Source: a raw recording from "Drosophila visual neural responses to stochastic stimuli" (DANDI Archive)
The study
The authors altered ion channel expression in single cell types of the Drosophila motion-detection circuit to ask how the timing of excitatory and inhibitory inputs relates to the speed tuning of direction-selective T4 (light edges) and T5 (dark edges) cells. CT1 is an amacrine cell that inhibits T4.

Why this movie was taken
It is one of many recordings across manipulated and control flies, not chosen for what it shows. Two-photon imaging (930 nm) of the optic lobe of a living female fly with RNAi against the calcium channel cacophony in CT1. T4 and T5 express GCaMP6f, brighter when calcium rises. Left: fluorescence, fixed contrast. Right: dF/F against each pixel's 25th percentile in this clip, black -38.4% to white +478.7%, dim pixels damped. Visual stimuli were used in the session, but what was shown during this clip and when is not stored; horizontal stripes or uniform flicker are probably stray stimulus light. The clip is the first 780 of 12762 raw frames, 4 averaged per frame (about 0.31 s), 0 to 59.69 s assuming 13 Hz (the series header says 3 Hz, taken to be an error). Smoothed by 1 px; apparently already motion-corrected, so black margins and jumps can occur; 4 raw frames were shifted back. No bleaching correction. Scale not recorded; view may be rotated or mirrored.

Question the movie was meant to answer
How do T4 and T5 calcium signals behave over time and across the field during visual stimulation when cacophony is targeted in CT1?

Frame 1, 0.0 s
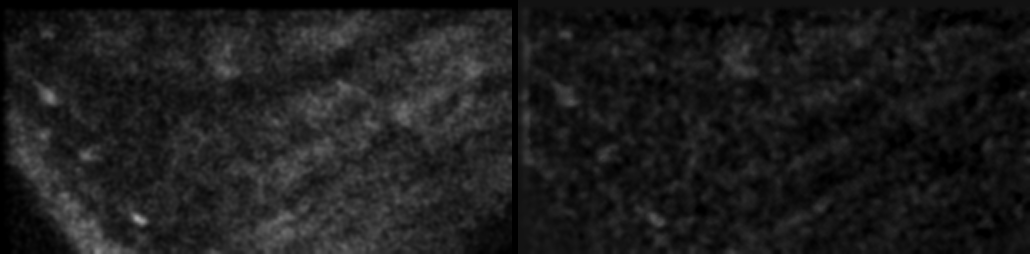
T4 and T5 are the first direction-selective neurons of the fly's ON and OFF motion pathways. T4 dendrites in medulla layer 10 compare light-edge signals from neighbouring points in visual space, and T5 dendrites in the first lobula layer do the same for dark edges. Both send axons to the lobula plate, where four layers each receive one preferred direction. Known work shows that fast excitation combined with offset inhibition makes each cell favour one direction and a range of speeds. CT1 is a GABAergic amacrine cell with many nearly independent local terminals. It contacts the null side of T4 dendrites in the medulla and of T5 dendrites in the lobula (PMC7069908), so it probably inhibits both (PMC8371135). Cacophony is the presynaptic calcium channel that drives transmitter release, so its knockdown should weaken or retime that inhibition, and GCaMP6f in T4/T5 reports the consequence.

At this moment the population is near its resting calcium level. dF/F is low and grainy throughout, including the close-up, with no column or layer standing out. Resting GCaMP6f fluorescence still outlines oblique bands of neuropil, probably lobula plate layers filled with T4/T5 terminals, separated by dimmer tissue. A few compact spots are slightly raised above their own baseline; these could be active processes or residual motion. Nothing yet reveals an effect of the knockdown.

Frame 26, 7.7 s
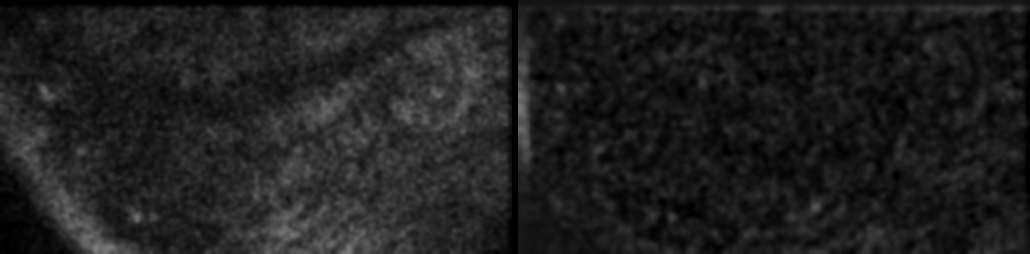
T4 and T5 show one weak, broad rise at the very start and then rest. Mean fluorescence climbs by about a fifth between the first frame and 0.3 s, holds to about 0.9 s and is back at its starting level by 4 s. Part of this may be stray stimulus light, because even the dark tissue rises by about 14%. A stretch of the outer band rises by about a third, however, and thin streaks along the neuropil bands stay raised to 1.5 s, so some terminals were probably responding. Three other flies recorded the same way, one of them a control, also rise in the first second, which points to the stimulus rather than chance. From about 4 s the population is quiet.

Brain movement contributes, because the tissue shifts at the same time. The neuropil's fine pattern also keeps changing, and by 7.7 s a ring-like outline has appeared in one band, probably because the living brain drifts through the focal plane. The compact spots flagged earlier now look more like fixed, GCaMP-filled processes or cell bodies moving in and out of focus than active ones: they persist for seconds, gain dark flanks at 5.2 s and fade by 7.7 s. The effect of cacophony knockdown in CT1 cannot be judged from so weak a signal.

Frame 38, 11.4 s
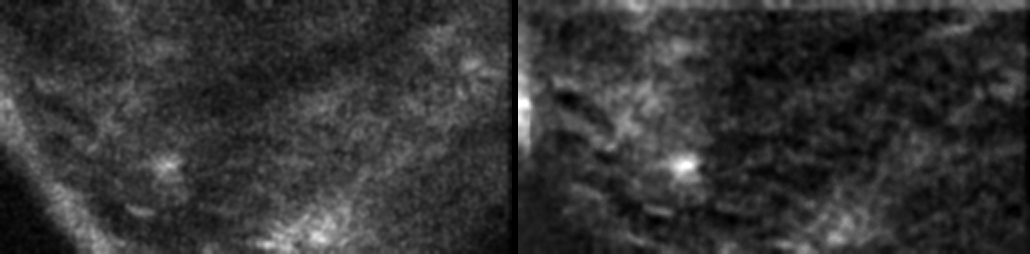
T4/T5 cells now show their first convincing calcium signals, arriving place by place rather than across the whole population. At 8.9 s a short stretch of the outer, edge-lying band brightens and has mostly faded by 9.5 s. The surrounding tissue barely moves, so this is probably a true transient. From 9.5 s a second group brightens in the oblique central band; by 10.2 s the signal extends along the band, and its brightest end stays raised through 11.4 s.

Such local, sequential activity fits a moving or patterned stimulus crossing the retinotopic map, each terminal responding as its own point in space is stimulated, but spontaneous activity is possible.

Between 10.8 and 11.4 s, patches and then a broader area with one intense spot appear between these bands. Paired dark and bright edges there, and loss of the ring-like outline, indicate tissue shift, so calcium and movement are probably mixed. Without stimulus timing or a control, nothing can be assigned to CT1 knockdown.

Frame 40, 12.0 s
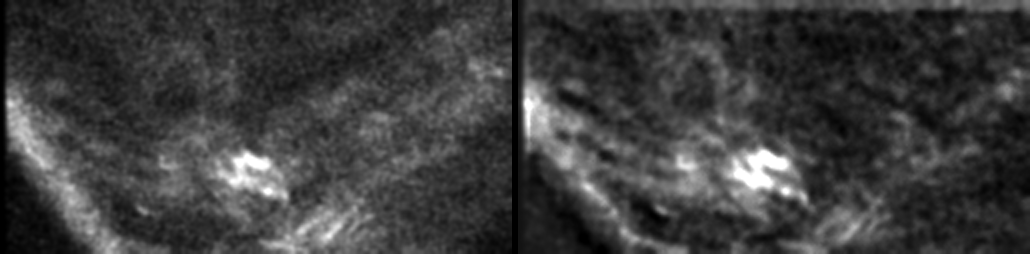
The T4/T5 cells between the two bands now give the strongest calcium signal so far, and it passes from one site to its neighbour in about 0.6 s. At 11.7 s the intense spot flagged earlier enlarges and dF/F saturates, while thin processes beside it begin to rise. By 12.0 s the first site has collapsed to a faint remnant, and an adjacent cluster of oblique, strand-like neurites, probably terminals or axons, saturates instead.

The remnant and a small nearby process hold their positions, so sideways drift does not explain the handover. This strengthens the case for real calcium here. An edge moving across the retinotopic map could recruit neighbouring columns this way, as could a spontaneous burst.

Focus still changes, however: processes sharpen at 11.7 s and blur again by 12.0 s. The first site's fall within one frame is quick for GCaMP6f, so axial movement probably contributes. Whether weakened CT1 inhibition enlarges these signals remains untestable here.

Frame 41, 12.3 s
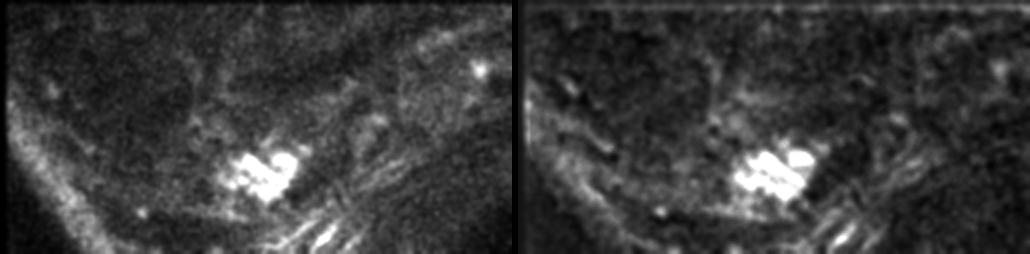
The active T4/T5 neurites now form a larger, more continuous cluster, so the calcium signal is still spreading locally rather than passing its peak. The oblique strands that were already saturated broaden and nearly merge along their length. A compact, rounded structure at their far end, which had little separate signal at 12.0 s, now saturates too, probably a neighbouring bouton or varicosity. The first site's remnant has faded, so activity continues in the same direction, toward the central oblique band.

The outer band dims in dF/F over the same interval, which rules out a field-wide brightness change. Continued recruitment of neighbouring retinotopic positions, with earlier sites decaying, would explain this, though a spreading spontaneous burst would look similar. The fine fibres in the central band also sharpen and brighten as focus shifts, so part of the apparent growth may be neurites entering the plane. Saturation hides the true amplitude, and the effect of CT1 knockdown remains untestable.

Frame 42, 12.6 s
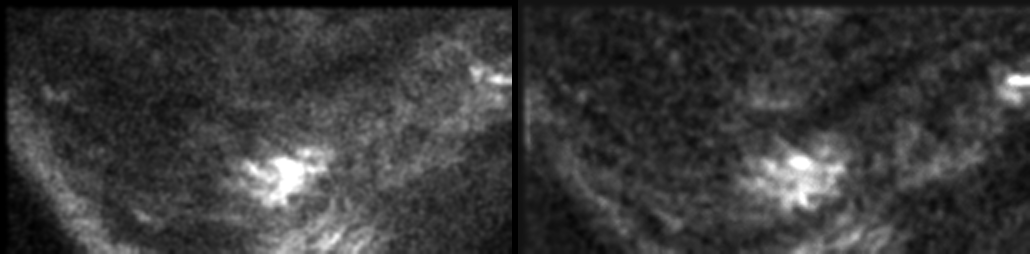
The first-recruited T4/T5 neurites are now past their calcium peak, while the latest-recruited structure stays active. The oblique strands, saturated in dF/F at 12.3 s, fall to an intermediate, patchy level. The rounded structure at their far end, probably a bouton or varicosity, shrinks but stays saturated in nearly the same position, so sideways drift alone does not explain the strands' decline. Beyond it, tissue that was dark now rises weakly, so the signal still creeps toward the central oblique band.

Decay in the order of recruitment fits neighbouring retinotopic columns responding in turn, though a spontaneous burst could do the same. GCaMP6f can lose much of its signal in 0.3 s, but the strands and central-band fibres also blur, so defocus probably exaggerates the fall.

Far from this cluster, a bright spot in the band gains an elongated, saturated neighbour. This could be a separate active neurite or a process entering the plane; one frame cannot decide.

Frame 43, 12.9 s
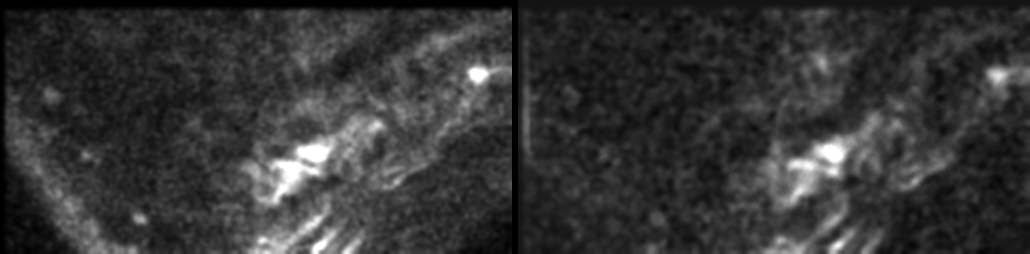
The T4/T5 neurites in the active cluster still have high calcium, and the strongest signal now lies one site further along the path of recruitment. Tissue beyond the rounded structure, only weakly raised at 12.6 s, now holds the saturated spot. The earlier site has dropped below saturation, and a thin process extends onward with a modest rise. The compact spots and the distant bright process keep their positions, so whole-field sideways drift cannot explain the step. Continued recruitment of neighbouring terminals would fit.

The optical plane has changed too. Blurred patches resolve into a branched, strand-like arbor, the fibres of the oblique bands sharpen, and the compact spots reappear. Focus alternates between successive frames, yet when neighbouring blurred and sharp frames are averaged the hot spot still moves steadily toward the central band from 11.8 to 12.9 s. The orderly spread is therefore probably real, even if single steps are exaggerated.

The distant process's elongated neighbour is mostly gone after one frame, so it was more likely a focus effect than sustained activity, although a brief transient remains possible.

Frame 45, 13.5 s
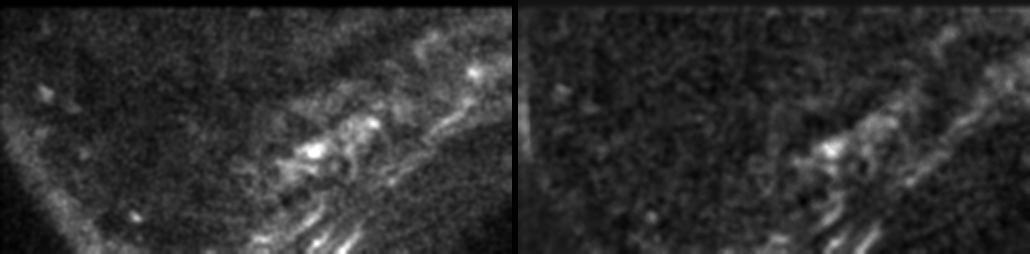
The T4/T5 cluster is now past its calcium peak, and the activity is no longer advancing. The oblique strands that had saturated, recruited before the brightest spot, lose nearly all their dF/F by 13.2 s and stay dark at 13.5 s. The brightest site holds its position and remains raised, though lower than at 12.9 s. Tissue beyond it, toward the central band, is only modestly active, with no new saturated site.

The whole field blurs at 13.2 s, so that drop alone would be ambiguous. By 13.5 s the fibres below the cluster and the compact spots are sharp again, yet the strands do not return. This favours real calcium decay, with earlier sites falling first, although the plane may not be exactly the same.

The distant bright process splits in two and then dims, while a long central-band fibre rises in dF/F as it sharpens. Both probably reflect axial movement more than activity. The decay cannot be linked to CT1 knockdown without stimulus timing or a control.

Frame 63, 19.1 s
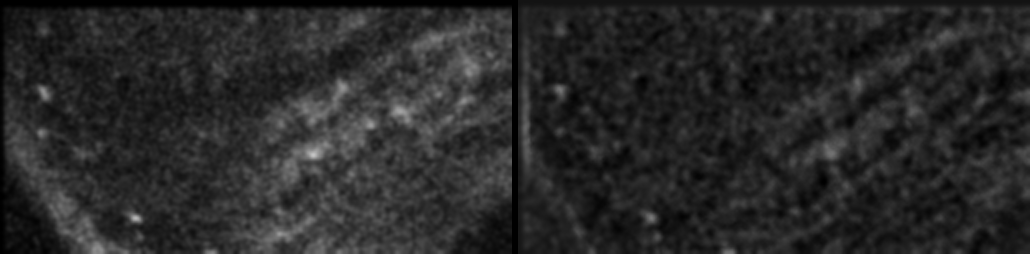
The T4/T5 cluster falls most of the way toward resting calcium, in steps rather than smoothly. The brain seems to swing between two focal planes from one frame to the next, so only frames with sharp compact spots are comparable. In those, the most active site has a dF/F of about 280% at 13.5 s, dips to about 220% by 14.8 s and then holds near 270% from 15.4 to 16.6 s. It drops to about 170% at 17.2 s and about 120% at 19.1 s, still above its level before the bout. Neighbouring terminals fade earlier or alongside it.

A plateau of several seconds outlasts GCaMP6f's own decay, so these neurites probably received continuing or repeated input before it tapered off. Fibres below the cluster lose most of their signal by 15.4 s but flare modestly near 16.3 and 18.2 s, when the far end of the upper oblique band also rises; input may have returned there, though axial movement contributes.

The bright site stays in place, so the directional spread has ended. Prolonged activity might follow weakened CT1 inhibition, but a longer stimulus would look the same.

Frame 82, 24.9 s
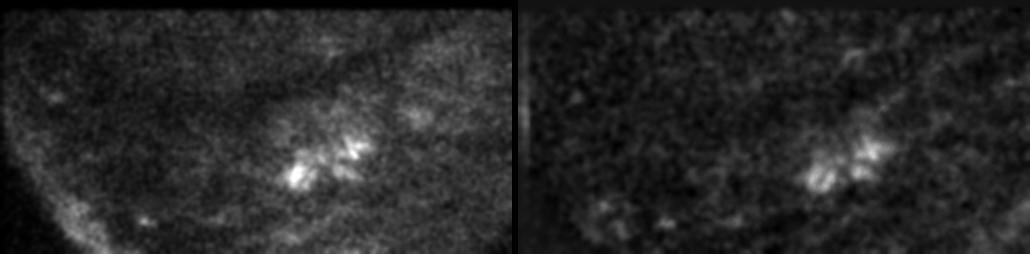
T4/T5 neurites enter a second bout, and activity sweeps across the tissue between the bands in about 1.5 s. Terminals strung along the central band brighten first, between 20.9 and 22.8 s, and are mostly back down by 24.0 s. At 23.4 s fine processes just inside the outer band rise. At 23.7 s a patch lights further in, at 24.0 s it stretches toward the central band, and at 24.3 s activity is shared between that tissue and the near end of the central band, where neurites carry the strongest signal at 24.9 s.

The steps run through sharp and blurred frames alike, and averaging neighbouring frames leaves the movement intact, so focus changes cannot produce the handover. Each site falls within about a second, as GCaMP6f should after brief input.

The path from the outer band across the dark tissue to the central band is the one followed in the first bout, in the same order, about 12 s later. A repeated stimulus crossing the retinotopic map in the same direction would probably produce this, and a chance spontaneous burst becomes unlikely. CT1's contribution remains untestable.

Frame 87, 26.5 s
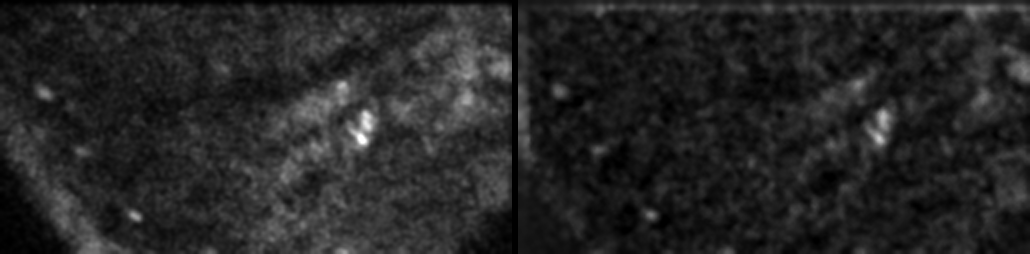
The second bout of T4/T5 activity contracts toward one end of the recruited row. At 25.2 s the patches resolve into a row of short, oblique strands along the band, probably neighbouring terminals or axon branches, with raised dF/F along most of its length. By 25.8 s most of the row has fallen to a faint trace, while a pair of strands at its far end, or just beyond, carries the strongest signal. The pair is still bright at 26.5 s.

The compact spots move only slightly, so sideways drift cannot explain this, and the comparison uses three sharply focused frames. The blurred frames at 25.5 and 26.2 s weaken the signal by defocus, so the pair's dip at 26.2 s is probably not calcium. Decay of most of the row, with its far end still active, fits a stimulus moving across retinotopic columns, although a small difference in plane could contribute.

A patch in the neighbouring band also responds: it peaks at 25.2 s and declines over about a second through sharp and blurred frames alike, as a brief calcium transient would. Two layers serving nearby points in space may be active together. Nothing here isolates CT1's influence.

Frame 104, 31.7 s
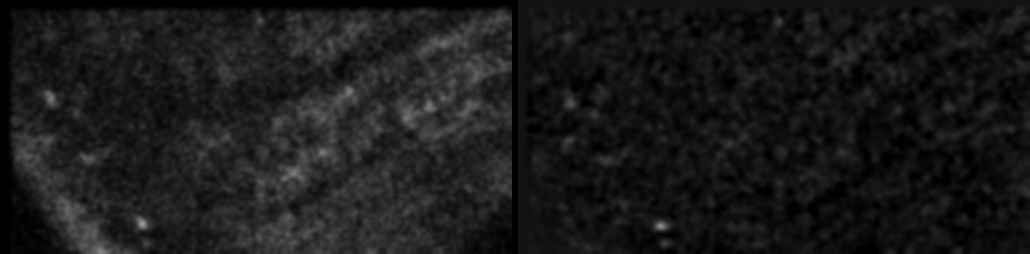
The second bout of T4/T5 activity ends, and the population returns to near-resting calcium. The last active pair of neurites is still near full strength at 27.1 s, weakens by 27.7 s, leaves only a trace at 28.0 to 28.3 s and has no clear signal by 28.9 s. At 28.3 s a compact reference spot is as sharp as at 26.5 s, so defocus alone is unlikely to explain the loss. The pair's brief change into three smaller spots at 27.4 s is probably a change of plane.

The pair therefore stays active for about two seconds and then falls within one, about as fast as GCaMP6f can decay, so its input probably stopped abruptly. This differs from the first bout's long tail. No neighbouring site takes over through 31.7 s, even where the bands are sharply resolved, so these GCaMP-filled terminals are present but quiet. Fluorescence also sinks by about a quarter across the field between 26 and 31 s, dark tissue included; that is probably less stray light from a dimmer screen. The compact spot that brightens at 31.7 s is probably refocusing.

Silence between bouts fits intermittent stimulation; a third bout near 33 s would support the suspected repeat. CT1's contribution remains unresolved.

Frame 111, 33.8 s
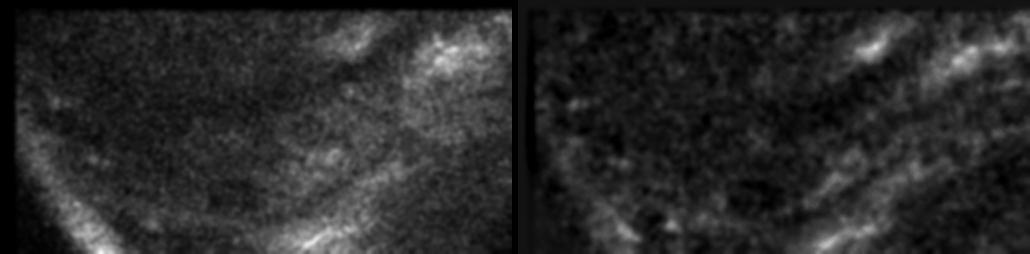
T4/T5 neurites enter a third bout of activity, and this time several regions rise nearly together. All are quiet through 32.6 s. By 33.2 s dF/F is up in the outer band, at the far end of the upper oblique bands and along fibres below the central band. At 33.5 s the upper signal resolves into side-by-side blocks, probably terminals or arbors of neighbouring columns. By 33.8 s it lies a little further along the band, and a separate patch appears in the next band.

The darker tissue between bands rises by less than a fifth while the far end of the upper band more than doubles, so stray light can explain only a small part. Onset near 33 s matches the predicted interval of about 12 s, which strengthens the case for a repeated stimulus. The same stretch of outer band and the same lower fibres opened the first bout, about 24 s earlier; the blocks in the upper band are new. A different stimulus direction could recruit several retinotopic regions and layers at once.

Focus also shifts: the long fibres sharpen at 33.5 s and the blocks blur by 33.8 s, so some fibre brightening may be partly axial movement. The patch in the next band lit in the second bout too and is probably calcium. CT1's contribution remains unresolved.

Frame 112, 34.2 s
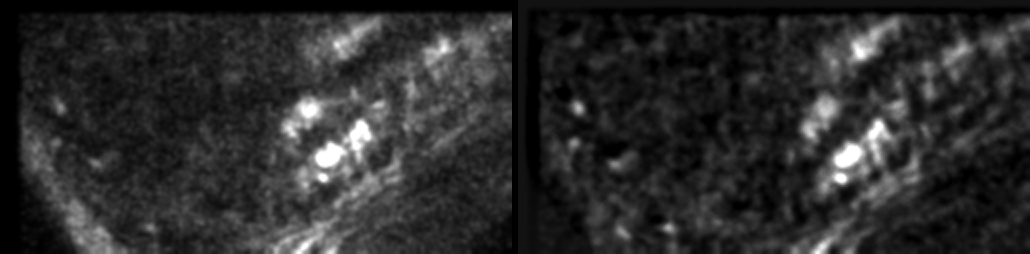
The third bout of T4/T5 activity now reaches the tissue between the bands, where a group of neurites goes from near rest to saturated dF/F within about 0.3 s. A large lobed structure, probably a swollen terminal or several unresolved boutons, saturates alongside a forked, branching process. Two rounded structures across a dark gap rise less. The separate patch flagged at 33.8 s also strengthens, while the upper oblique band and the outer band fall, so the change is not field-wide.

Compact spots and long fibres sharpen at the same time, so refocusing exaggerates the jump. It probably does not explain it all, because this tissue was quiet in sharp frames between bouts. Bands first, then the tissue between them, repeats the broad order of earlier bouts and supports a recurring stimulus. Several sites appear in a single frame, however, so no direction of spread can be read. Whether weakened CT1 inhibition enlarges the response remains untestable.

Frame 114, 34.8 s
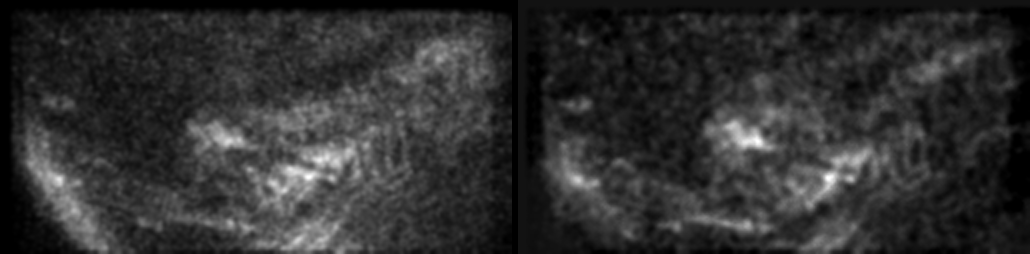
The third bout's T4/T5 activity spreads further along the tissue between the bands, then appears to fall from its peak as the brain moves sharply. By 34.5 s the lobed structure's neighbours have joined in: oblique strands beside it saturate, and the nearer of the two rounded structures across the dark gap brightens strongly while its partner dims. The upper oblique band has faded by then, so recruitment is still local. GCaMP-filled neurites of adjacent columns responding in turn would fit.

By 34.8 s the cluster is dimmer and broken into fine strands, and a separate patch lies well beyond the rounded structures, toward the outer band. Compact spots move too little for sideways drift to carry the rounded structures there, but a long fibre and looped processes appear at the same time, so the plane has clearly changed. The patch may be newly active or simply newly in view, and the apparent decline is equally uncertain. CT1's contribution stays unresolved.

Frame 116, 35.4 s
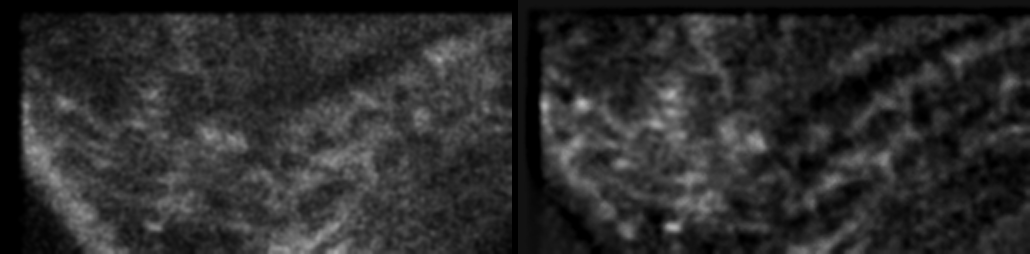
The third bout's T4/T5 activity leaves the central band and sweeps toward the outer band, so it runs opposite to the first two bouts. The separate patch is still saturated at 35.1 s, now a short streak, even though the rest of the field blurs and the long fibre below disappears, so the doubt I left at 34.8 s shifts toward genuine calcium. The strands recruited earlier lose most of their signal over the same step, partly through defocus.

By 35.4 s the patch has dropped to two weak remnants, and many spots and thin processes rise across the tissue just inside the outer band. This is the tissue that lit at the start of the first bout, before activity reached the central band, and the overall pattern now resembles 11.5 s played backwards. Terminals there are therefore probably being recruited last. A stimulus moving the other way across the retinotopic map would explain the reversed order.

The brain also moves sharply. The outer band and fibres shift, and dF/F shows paired dark and bright stripes along the oblique bands, so the sharpness and number of the new spots are partly due to movement. The displacement is small beside the distance the activity travels.

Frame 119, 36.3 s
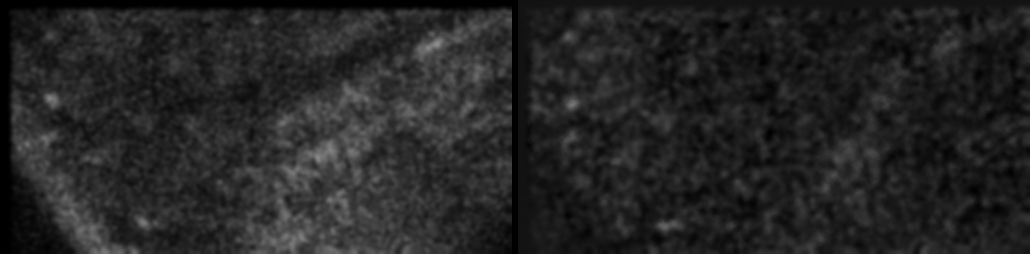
The sweep reaches its end beside the outer band, and the T4/T5 population falls back toward resting calcium within about a second. The tissue between the outer and central bands loses most of its raised dF/F by 36.0 s. Its last bright site, a small cluster beside the outer band at 35.7 s, fades in the next step. Compact spots are sharp at 36.0 s, so general blur does not explain the loss. The scattered spots of 35.4 s fade over the same second, at a speed that fits GCaMP6f decay after brief input, although movement blurs their fate.

The brain is still settling after its jump. At the far end of the upper oblique band, a ring-like outline becomes a filled blob and then a thin streak, as expected when the plane passes through a rounded, GCaMP-filled structure.

Central-band terminals keep only a faint, diffuse rise. The dark tissue stays about a quarter brighter than before the bout, which is more like stray light from a brighter screen than calcium; if so, this sweep accompanied brightening and was probably a T4 response to a light edge. CT1's role remains untestable.

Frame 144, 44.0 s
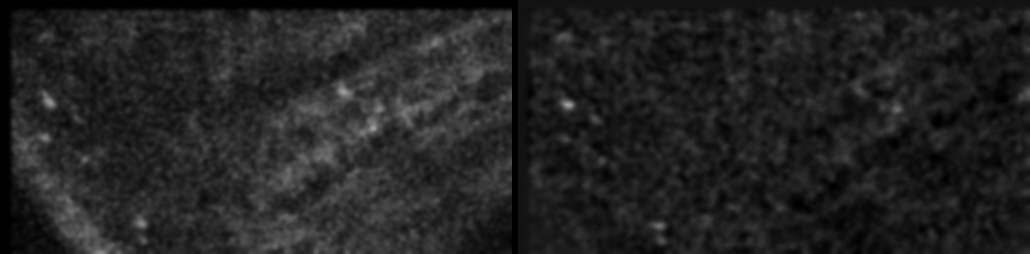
T4/T5 activity returns in the central band and then moves to the upper oblique band, where it becomes strong and sustained. At 36.6 s the site in the central band that stayed active longest in the first bout brightens to about 250% dF/F. It fades by 37.2 s as a row of blocks along the upper band rises, and by 37.5 s the row is saturating, with a large lobed centre and smaller spots at both ends, probably terminals of neighbouring columns. The compact spots hold their positions, so the handover is not drift. The central-band site flickers up again briefly at 39.1 to 39.4 s.

After this first step the activity stays in place. The row is still bright at 38.8 s, weaker at 40.0 s, a faint streak by 41.5 s and gone by 42.8 s, and it largely keeps its shape while fading. The band's fibres are sharp at 42.8 and 44.0 s without it, so defocus cannot explain the loss.

Decay over about three seconds outlasts GCaMP6f alone and suggests continued input that then tapered, as from a stimulus lingering at one retinotopic position. Weakened CT1 inhibition could prolong it too, but this clip cannot test that.

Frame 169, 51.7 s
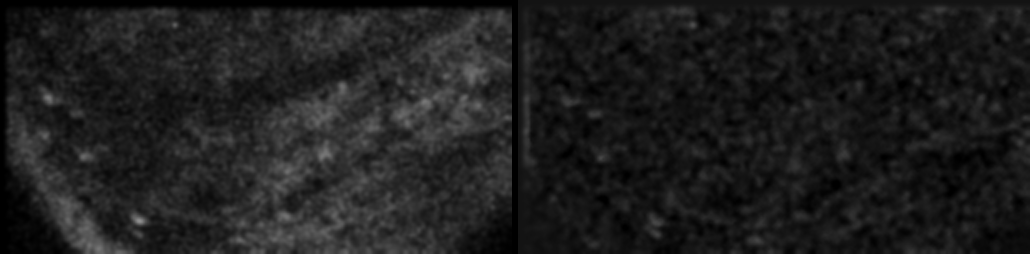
T4/T5 neurites enter a fourth, brief bout in which activity passes from the bands into the tissue between them. A branched process at the far end of the upper band is visible from 45.5 s and may be the first to respond, or may have entered the plane. From 46.2 s two patches rise together across a dark gap, one in the upper tissue and one at the near end of the central band, each with an intense core at 46.5 s. At 47.1 s both are weaker, and a lobed cluster in the tissue between the bands saturates, the strongest signal of the bout. It is still bright at 47.4 s, faint at 47.7 s and gone by 48.0 s.

The tissue shifts sideways at this time, but by far less than the distance between the sites, so displacement cannot explain the handover. The cluster also lit in the earlier sweeps. Activity again moves away from the central band, as in the third bout and opposite to the first two.

Onset about 12 to 13 s after the third bout supports a recurring stimulus. The cluster's fall within a second fits GCaMP6f decay after brief input. Several spots along the bands brighten modestly from 48.6 to 49.8 s, partly from refocusing, and the population is quiet by 51.7 s. Such variable duration gives no evidence that CT1 knockdown itself prolongs responses.

